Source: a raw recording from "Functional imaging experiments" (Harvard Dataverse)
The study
27 tethered flies express GCaMP6s and tdTomato in one mushroom body output neuron type (MBON03, MBON04 or MBON22). Each is imaged in five 5-minute trials: alone, before, during, and 1 h and 2 h after a second fly enters. Housing (single or group) is inferred from file labels.

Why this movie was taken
It is epoch 3 of 5, second fly just let into the arena, for a head-fixed adult female on an air-supported ball, inferred group-housed. The same fly's alone trial is the control. Single-plane two-photon imaging shows neurites of MBON04 (MBON-beta'2mp-bilateral). Three panels show one field: top, GCaMP6s (green, calcium); middle, GCaMP6s dF/F, black (0 or less) to pale yellow (2 or more), F0 being each pixel's 20th percentile; bottom, tdTomato (magenta, calcium-insensitive structural marker). 300 frames, 1.00 s apart, 0 to 300.6 s from scan start, each the mean of 8 raw frames; 0.311 µm/pixel; orientation unknown. No timed stimulus; walking and encounters are not shown. Images are rigidly aligned on tdTomato and smoothed, with edges filled by reflection. Focal drift, deformation and bleaching are uncorrected, so changes shared with tdTomato may not be calcium. The authors excluded the first minute because laser onset appeared to affect fluorescence.

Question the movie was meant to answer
Does calcium in MBON04 neurites change during this epoch, when and where, and is any change absent from tdTomato?

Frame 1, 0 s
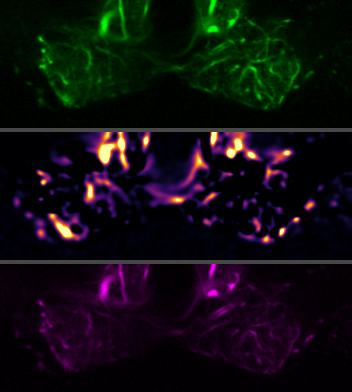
MBON04 is a mushroom body output neuron that reads Kenyon cell activity in the β'2mp compartment. In other work it belongs to a glutamatergic group excited by cholinergic Kenyon cells, and dopamine adjusts the strength of those synapses, so that experience can change behavioural drive (PMC4273437, PMC9733945). Each hemisphere has one such cell, with sparse dendrites in β'2mp and dense axons to both hemispheres (PMC4273437). Here the neurites form a fine, branching arbor on each side of the brain, joined by thin processes that cross the midline, with thicker neurites entering above. A single plane cannot show which branches are dendrite or axon, but arbors this dense on both sides are probably largely axonal, perhaps with branches of both cells on each side.

The experiment asks whether a newly arrived fly changes calcium in these neurites. GCaMP6s would brighten as calcium enters during spiking or synaptic input, while tdTomato should stay steady.

At scan start, GCaMP6s already stands well above each pixel's low baseline in the thick neurites, the midline fibres and patches at the arbor edges, while many equally well-labelled inner branches sit near or below it. That patchwork could reflect uneven calcium, but a slightly different focal plane would probably produce it too, because tdTomato outlines the same neurites. Laser onset and bleaching may also raise this opening signal, so it cannot yet be read as a social response.

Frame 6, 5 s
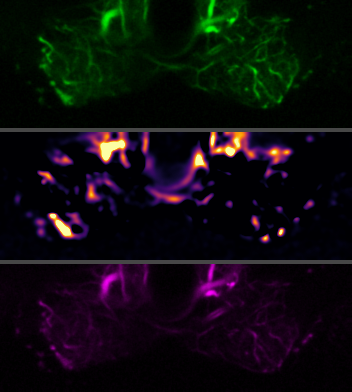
The brain most likely shifts in depth here, carrying different MBON04 branches into the imaging plane; no separate calcium response can be made out. For the first 3 s both markers hold nearly still, so calcium in these neurites shows no large transient. Then, within about a second, a thick side branch appears beside the entering neurite on one side, and a forked process becomes clear between the midline fibres and that side's arbor, while other inner branches fade. tdTomato reveals the same new branches, and real neurites do not grow or rearrange that fast.

The high dF/F near the entry neurites and its loss across the inner arbor therefore largely follow which branches are in focus. The new position persists at 5 s. Probably a posture change, muscle contraction or haemolymph pressure moved the brain, though the fly's behaviour is not shown. This strengthens the earlier suspicion that focal plane shapes the opening patchwork.

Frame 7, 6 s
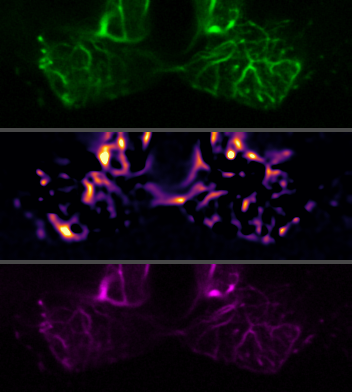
The brain moves again within this second, so different MBON04 branches enter the plane and no separate calcium response can be isolated. The thick side branch by one entry neurite and the forked process near the midline, both recently revealed, are gone. On the other side, the entry neurites now join in a loop, and a star-shaped branch point and finer twigs sharpen within the arbor across the midline. tdTomato gains and loses the same processes, so the scattered dF/F rises in that arbor and the fall near the entry neurites mostly track depth.

The position seen at 5 s was therefore brief, which fits a transient body movement better than steady drift, though the cause remains a guess.

The midline fibres stay above baseline through the shift, but their shape changes in both markers. They could hold raised calcium, or simply lie out of focus when their baseline was set.

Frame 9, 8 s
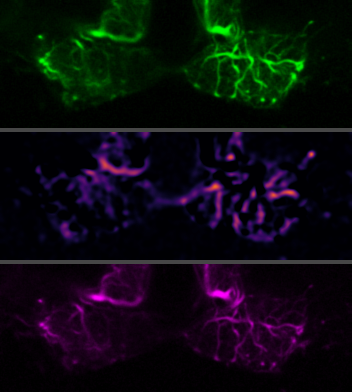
The MBON04 arbor keeps shifting through the imaging plane, slightly by 7 s and much more by 8 s, and no separate calcium response can be made out. In the arbor that held the star-shaped branch point, a thick trunk with descending branches now comes into focus. On the other side, the loop of entry neurites gives way to a nearly horizontal process, and tdTomato shows both changes.

Many of these newly sharp branches are bright in GCaMP6s yet only modestly above baseline, or not at all. Their baseline must therefore be high, which suggests that the brain is moving toward a depth it occupies for much of the trial. The earlier, stronger dF/F would then partly mark a less usual position, although laser-onset effects could add to it.

The midline fibres dim in both markers as their dF/F falls, which weakens the case for raised calcium there. A small calcium decline could still be hidden beneath the movement.

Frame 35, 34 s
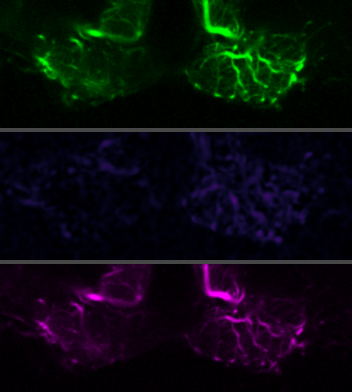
The MBON04 arbors lose GCaMP6s signal until about 20 s and then regain some of it, which suggests a small calcium rise on top of continuing depth drift. GCaMP6s in the arbors falls by roughly 8 to 10% relative to tdTomato between 8 and 19 s, then recovers by about 5 to 8% within a few seconds and stays near that level to 34 s. Both sides follow the same course, and the view in tdTomato is nearly the same at 18 and 21 s, so movement alone explains the recovery poorly.

Depth sets which branches stand out. The brightest dF/F lies on the horizontal process, the trunk's medial extension and a lateral branch at 21 to 25 s, and it fades there by 34 s as tdTomato loses the horizontal process and regains the upright entry neurite.

At 34 s what remains is weak but spread through the fine neurites, mainly in the arbor with the trunk, so the arbors are not at their lowest. The midline fibres are almost gone, as expected if they lie out of plane. The early decline could be laser-onset settling, or calcium falling after the movements.

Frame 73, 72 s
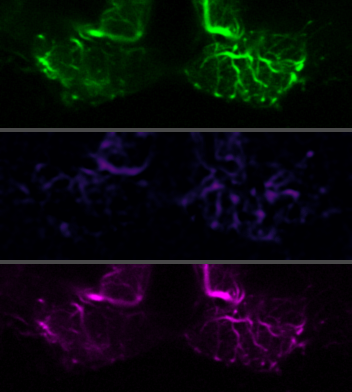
The MBON04 arbors fall quiet, then probably undergo an abrupt shared calcium rise at 47 to 48 s. The diffuse signal left at 34 s is largely gone by 40 s, and from 41 to 45 s both arbors sit about 8 to 10% lower in GCaMP6s relative to tdTomato than at 34 s. Within about two seconds the fine neurites on both sides then brighten by roughly 10%, while tdTomato keeps the same branches and changes by only 2 to 3%. The signal declines over the following 8 s, as expected if spiking or synaptic input had ended and calcium was clearing.

A shallower cycle follows: GCaMP6s dips to a second low near 62 s and recovers by 67 s, again on both sides together, then holds to 72 s. A cell whose branches reach both hemispheres would produce such joint changes.

Throughout, the horizontal process, the trunk's medial extension and a few lateral branches keep raised dF/F, and tdTomato shows the first two clearly, so depth probably sets that fixed pattern. Laser-onset effects cannot be excluded before 60 s, although a sudden rise at 47 s fits them poorly. No encounter can be linked to it.

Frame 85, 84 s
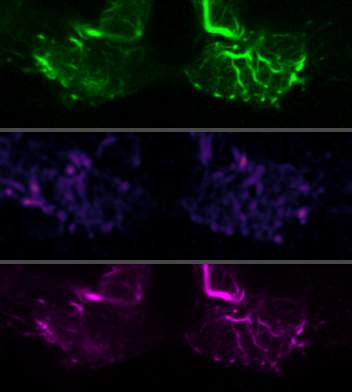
The MBON04 arbors on both sides probably have a small shared calcium rise at the end of this interval, building from about 81 s to 84 s. The brain first rocks between nearby depths: dF/F along the horizontal process is clear at 72, 76 and 82 s but weak at 78 and 80 s, when small spots and the upright entry neurite stand out instead.

From 81 s a diffuse GCaMP6s elevation spreads through the fine neurites, and by 84 s it is about 7 to 10% above its level at 79 s relative to tdTomato. It is somewhat clearer in the arbor without the trunk. tdTomato brightens by only 3 to 4% when compared with quiet moments at a similar depth. Spikes invading both arbors, or input common to the two sides, could do this.

Depth changes too. The horizontal process and the trunk's medial extension fade in both markers by 84 s, and the strongest dF/F spots lie on lateral twigs and entry branches that tdTomato shows rearranged, so those spots may partly be movement. The diffuse signal builds over several seconds and through two different depths, which favours calcium. No encounter is visible to link it to.

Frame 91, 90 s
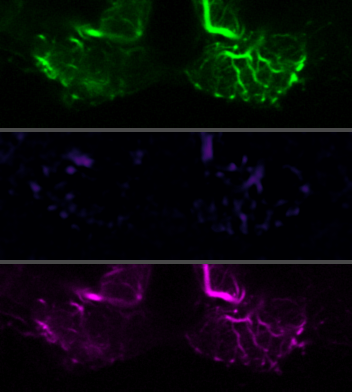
The MBON04 arbors lose the small shared GCaMP6s elevation seen at 84 s, which strengthens the case that it was a brief calcium rise. The diffuse dF/F falls by about half on both sides by 86 to 87 s and keeps declining to scattered spots by 90 s, while tdTomato shows no comparable overall dimming. A decay over several seconds suits GCaMP6s, and spikes or synaptic input reaching both sides could have caused the rise.

Depth still flickers, since the horizontal process briefly regains dF/F at 85 s. But by 90 s the upright entry neurite and spots beside the opposite entry neurite again resemble 84 s, and tdTomato outlines much the same branches, yet the fine neurites are near baseline. Similar depth with less GCaMP6s is hard to explain by movement alone. The lateral twigs also lose dF/F while tdTomato still shows them, so part of their signal was probably calcium too. The event remains small and cannot be tied to an encounter.

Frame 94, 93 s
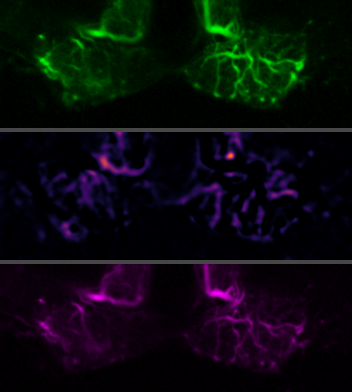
The MBON04 arbors stay quiet until 92 s, then the brain shifts depth within a second, so the sudden dF/F rise at 93 s is mostly new branches entering the plane. From 90 to 92 s both markers hold nearly the same view and the fine neurites remain near baseline. This shows that the 84 s elevation does not return during a brief still period.

At 93 s, GCaMP6s strengthens along the horizontal process and its upright connection on one side, and along the trunk's medial extension, descending branches and a lateral branch on the other. tdTomato brings out the same processes and a curved branch inside the first arbor, while the opposite upright entry neurite weakens in both markers. A body movement probably displaced the brain.

The midline fibres regain slight dF/F, but tdTomato there is too faint to separate calcium from depth. A small calcium rise could be hidden under the shift, so a response would need to outlast it at a steady depth to be convincing.

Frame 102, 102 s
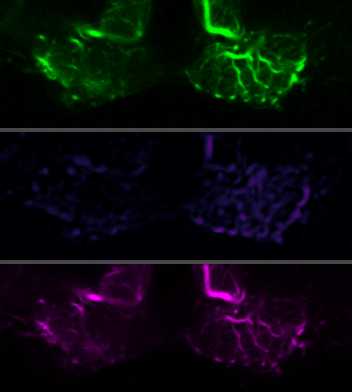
The strong dF/F at 93 s proves to be mostly movement, but it gives way to a probable shared calcium rise. MBON04 returns close to its usual depth by 95 s, and the signal along the horizontal process and the trunk's medial extension collapses as tdTomato loses the medial extension and regains the thick upright entry neurite on the trunk side.

At 95 to 97 s an even GCaMP6s elevation fills the fine neurites of both arbors, about 12 to 15% above its level at 91 s relative to tdTomato. Compared with quiet moments at a similar depth, tdTomato is brighter by only 1 to 2%. Spikes invading both arbors, or common input, could cause this, perhaps alongside the body movement that shifted the brain. Around 96 to 98 s the horizontal process and medial extension partly regain dF/F, suggesting a smaller depth shift.

The two sides then decay at different rates. By 102 s the arbor without the trunk is near baseline, while the trunk-side arbor still holds a weak elevation in its fine neurites and rim, so calcium may clear more slowly there or be held up by local input. Its entry neurite also stays bright, but tdTomato matches that, so depth explains the entry neurite.

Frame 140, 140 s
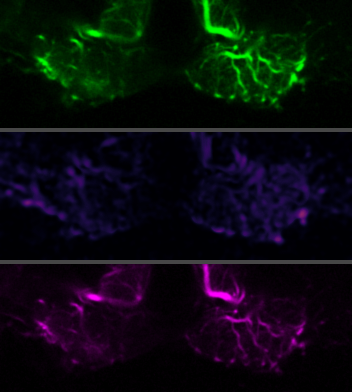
The MBON04 arbors undergo a clear shared calcium rise that starts abruptly at 125 s, the best candidate so far. The weak trunk-side elevation first fades to scattered spots by about 110 to 115 s, and a small bump at 116 to 118 s comes and goes. Then, within about a second, GCaMP6s rises by roughly 7 to 9% relative to tdTomato in both arbors, with diffuse signal throughout the fine neurites. tdTomato is only 2 to 3% brighter than at quiet moments of similar depth. So sudden and joint a start suggests a burst of spikes invading both sides, probably driven by synaptic input, although the source is not visible.

The two sides then differ. The trunk-side arbor stays high until about 134 s, while the opposite arbor peaks near 129 s and is back near baseline by 135 s. Both are low at 138 s, just after a brief depth shift that shows new branches in both markers at 137 s, and both rise again at 139 to 140 s in a second bout.

Hot spots along the lateral edges and the trunk-side entry neurite also vary with depth, so they are a poor guide to arbor activity. No encounter can be linked to either bout.

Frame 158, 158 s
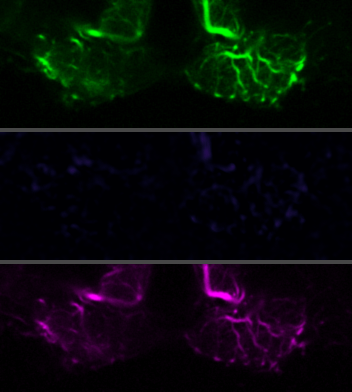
The second bout of raised calcium in the MBON04 arbors runs its course here, and its decline supports calcium more than depth as the cause. Diffuse GCaMP6s elevation persists in both arbors from 140 to about 148 s, at similar strength on the two sides, then drops by 149 to 150 s and fades to baseline by 155 to 158 s. tdTomato keeps nearly the same branches at 140 and 158 s and dims only slightly, so little tissue movement is available to explain the loss.

This bout lasts about 10 s, as did the one before the dip at 138 s. Each outlasts a typical single GCaMP6s transient, so sustained or repeated spiking, probably under Kenyon cell input, had likely been holding calcium up. The joint fall on both sides is what neurons with branches in both hemispheres would show, although input common to the two sides could do the same.

At 146 to 147 s the strongest dF/F moves to the horizontal process and inner branches in both markers, so a brief depth shift sharpened that moment. No encounter can be linked to the rise or its end.

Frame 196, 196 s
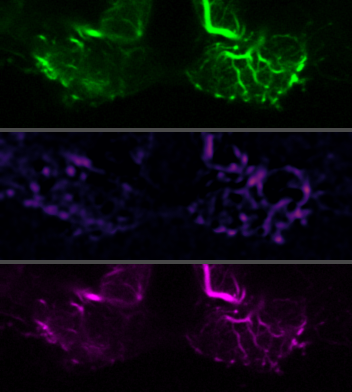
The MBON04 arbors probably have three calcium rises in this interval, led by the arbor without the trunk. After a brief depth shift at 160 s, diffuse GCaMP6s elevation fills that arbor by 162 to 163 s, about 10% above baseline relative to tdTomato, and the trunk-side arbor follows more weakly by 164 s. It fades by 173 s. A shorter rise at 174 to 176 s is gone by 178 s.

At 184 s the opposite arbor steps up again by about 7% within a second and holds a plateau until 192 s, while the trunk-side arbor climbs more slowly to a similar level by 191 s. tdTomato is at most 1% brighter than at quiet moments of similar depth through most of this plateau, so calcium is the better explanation. Sustained spiking or input, perhaps from Kenyon cells, could hold it up. The different time courses suggest that local input or clearance differs between the sides.

By 194 to 196 s the plateau is easing. The bright spots, curved lateral branch and upright entry neurite that dominate at 196 s appear as tdTomato changes too: the entry neurite strengthens and the horizontal process weakens. That vivid pattern therefore mostly marks depth on top of calcium that is still raised. No encounter is visible to explain these events.

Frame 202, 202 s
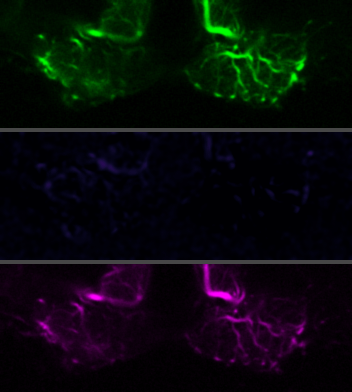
The calcium elevation in the MBON04 arbors runs down over about five seconds. GCaMP6s relative to tdTomato declines gradually on both sides from 196 s and reaches baseline by 201 s, as expected when spiking or synaptic input, perhaps from Kenyon cells, has stopped and the cell is clearing calcium.

The apparent fall in dF/F between 196 and 197 s is much steeper, nearly by half, but the brain also moves in that second. The upright entry neurite weakens in both markers, and the spots and curved lateral branch fade with it. Correcting for tdTomato leaves only a small change, so depth explains most of that step.

At 198 s dF/F favours descending twigs and the lateral rim, and at 199 s part of the earlier pattern returns. The GCaMP6s-to-tdTomato level stays nearly flat through both, so this is probably a partial return to the earlier depth and not renewed input.

By 201 to 202 s the trunk-side fine neurites are at or below their low baseline, with only sparse traces opposite. The faint signal left along the horizontal process probably reflects depth, because tdTomato also shows that process more clearly than at 196 s.

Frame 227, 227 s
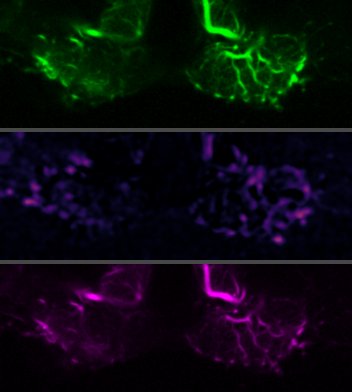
The MBON04 arbors stay quiet for most of this interval, then calcium rises abruptly on both sides at 227 s. From 202 to 226 s GCaMP6s in the fine neurites stays within about 3% of baseline relative to tdTomato, with at most a slight swell near 213 to 217 s. The spots and branches that appear in dF/F at 211, 219 and 223 s come with a brighter upright entry neurite in both markers, so they mark depth and not fluctuating input.

Between 226 and 227 s the arbors brighten together by about 5 to 6% relative to tdTomato, and GCaMP6s spreads through the fine neurites and the curved lateral branch. tdTomato at 227 s shows much the same branches as a second earlier. A burst of spikes reaching both sides, or common input, perhaps from Kenyon cells, could do this.

The fine neurites gain most and the trunk less. The trunk still rises, so the whole arbor takes part, with the fine branches changing more. The brightest spots at the edges coincide with a shift toward the depth seen at 196 s, so part of their strength is probably movement. No encounter can be linked to the rise.

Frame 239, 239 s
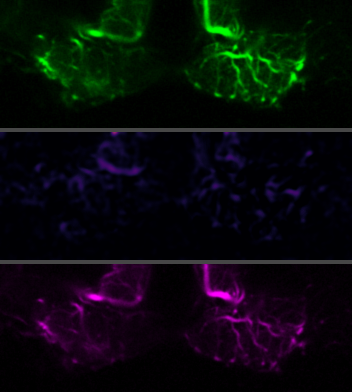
The calcium rise in the MBON04 arbors holds for about seven seconds and then wanes, while small depth shifts alter which branches show it. GCaMP6s peaks on both sides at 228 s, about 10% above the preceding quiet level relative to tdTomato, and stays raised through 233 s. The dF/F pattern weakens at 231 s and is vivid again at 232 s, but the corrected level barely changes, so those swings are mostly depth.

By 235 to 236 s the elevation has fallen by more than half on both sides, with little tdTomato change. That fits calcium clearing over seconds as shared spiking or input, perhaps from Kenyon cells, declines. It does not return fully to the quiet level seen near 220 s.

Around 237 to 238 s a smaller rebound of about 2 to 3% follows in both arbors. Brief renewed input could cause it, though so slight a change cannot be separated confidently from depth. By 239 s it has eased.

The dF/F then along the horizontal process is probably movement, because tdTomato also shows that process and the trunk's medial extension more clearly. No encounter can be linked to these changes.

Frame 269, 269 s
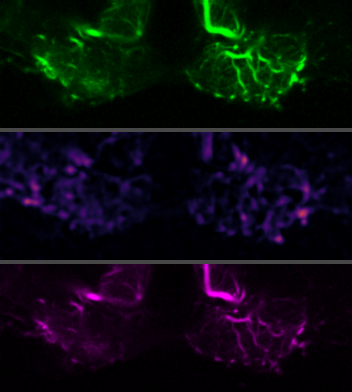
The MBON04 arbors hold raised calcium from about 240 to 248 s, fall quiet, then undergo a stronger shared rise by 269 s. In the first event GCaMP6s climbs on both sides to about 10 to 12% above baseline relative to tdTomato by 243 s and stays there for several seconds, through a brief depth shift at 247 s that reveals the horizontal process in both markers. It is halved by 249 s and gone by about 252 to 257 s. A plateau this long suggests sustained or repeated spiking.

Depth then shifts slightly: the horizontal process and the trunk's medial extension weaken in both markers, while the inner arbors stay at or below their low baseline through 265 s.

From 266 s, dF/F spreads through the fine neurites of both arbors, and by 269 s GCaMP6s has gained roughly 15 to 20% relative to tdTomato. tdTomato itself brightens only a little, and many faint edge spots at 264 s reappear much brighter, so calcium is the better explanation. Spikes or strong input shared by both sides, perhaps driven by Kenyon cells, could cause this. The trunk rises too, but by less than the fine twigs. The upright entry neurite was already bright in both markers, and some edge spots probably also reflect depth. No encounter can be linked to either rise.

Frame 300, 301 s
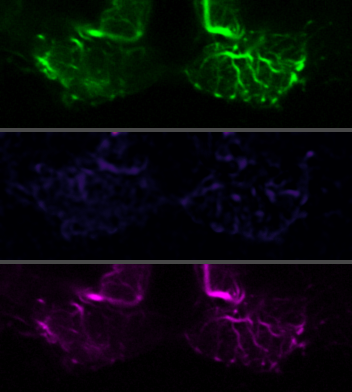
The MBON04 arbors keep calcium raised for the rest of the epoch, in three overlapping waves. The rise of 269 s peaks at about 270 to 273 s, eases to roughly half on the trunk side by 279 s, and less on the other side. A second wave crests near 285 to 287 s, stronger on the trunk side, where diffuse signal fills the areas between the bright twigs. It recedes by 295 s. A third lifts both arbors by 5 to 10% relative to tdTomato within two to three seconds, from 296 to 298 s. Between waves neither arbor returns to the level seen just before 266 s.

tdTomato keeps nearly the same branches from 269 to 296 s, and at the crests it is only 2 to 5% brighter than at quiet moments of similar depth, against 16 to 25% for GCaMP6s. Repeated bouts of spiking or synaptic input, perhaps from Kenyon cells, explain this better than movement. The entry neurite and several edge spots stay bright between waves, and depth likely contributes there.

By 301 s those spots are largely gone, and tdTomato shows the horizontal process and the trunk's medial extension more clearly. Movement therefore explains much of the final change in pattern, yet both arbors remain about 10% above baseline after correction. None of these waves can be tied to an encounter, because behaviour is not shown.

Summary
MBON04 collects Kenyon cell input in the β'2mp compartment, where, in other work, dopamine adjusts the synapses so that experience can change behavioural drive. In other work each cell has sparse dendrites there and dense axons in both hemispheres (PMC4273437), so the arbors seen here are probably largely axonal. GCaMP6s reports calcium in them, and tdTomato shows when the brain itself has moved.

From 0 to 8 s the brain shifted repeatedly in depth, so different branches entered the plane and the large dF/F mostly marked movement and possibly laser onset. Within the excluded first minute the arbors were quietest at 41 to 45 s, and a sudden joint rise followed at 47 to 48 s.

Probable calcium rises then came and went: at 81 to 86 s, near 96 s, from 125 to 135 s, 139 to 149 s, 162 to 171 s, briefly at 175 s, from 184 to 196 s, 227 to 234 s and 240 to 248 s, then in three waves cresting near 271, 286 and 298 s. Quiet periods separated most of them, notably at 155 to 160, 201 to 226 and 252 to 265 s. Brief depth shifts continued, notably at 93, 137, 160, 247 and 301 s.

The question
The movie answers this largely. Calcium probably does change, mainly in the fine neurites of both arbors, by about 10 to 20% relative to tdTomato. At matched depth tdTomato changes by at most 5%. The best evidence is the abrupt rise at 125 s, the plateau from 184 to 192 s, and the rise from 266 to 271 s, each with tdTomato nearly steady. The horizontal process and upright entry neurite brighten and dim almost entirely with tdTomato, so their dF/F mainly marks depth, as do most of the vivid patterns at 0 to 8, 93, 196 and 211 s.

The same fly's other trials show such fluctuations too. After the first minute, the spread of slow, joint fluctuation was about 4% here, against 3% alone, 3% before the second fly entered (a trial with a large shift in depth) and 4% an hour later. Activity therefore does not require the second fly. It was somewhat greater here than in the alone trial, but one fly with encounters hidden cannot show that company caused this.

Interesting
First, the two arbors rise and fall together with no measurable delay at one frame per second (correlation about 0.8 after 60 s), and neither side always leads in strength. The simplest explanation is that each cell sends axons to both sides, so its spikes reach both. Common input or coupling could add to this. I am fairly confident of the shared timing, less so of the asymmetries, such as 162 to 190 s on one side and 286 s on the other, since tilt could mimic them. Labelling one cell alone would test it.

Second, the thick trunk follows the same time course as the fine twigs at a little over half the size. Calcium may enter mainly at fine branches and terminals, or the trunk's volume may dilute it. Confidence is moderate, because out-of-focus light could also contribute. Volumetric imaging of the GCaMP6s-to-tdTomato ratio would help.

Third, the rises recur without a timed stimulus and often last 7 to 12 s, longer than one transient would. Walking is a candidate, since other work finds brain-wide activity tied to bouts of walking (PMC10168698), but the starts of the rises do not clearly coincide with brain movement here. Confidence in the recurrence is good, in any cause low. Synchronised ball and fly tracking could separate walking, encounters and internal state.

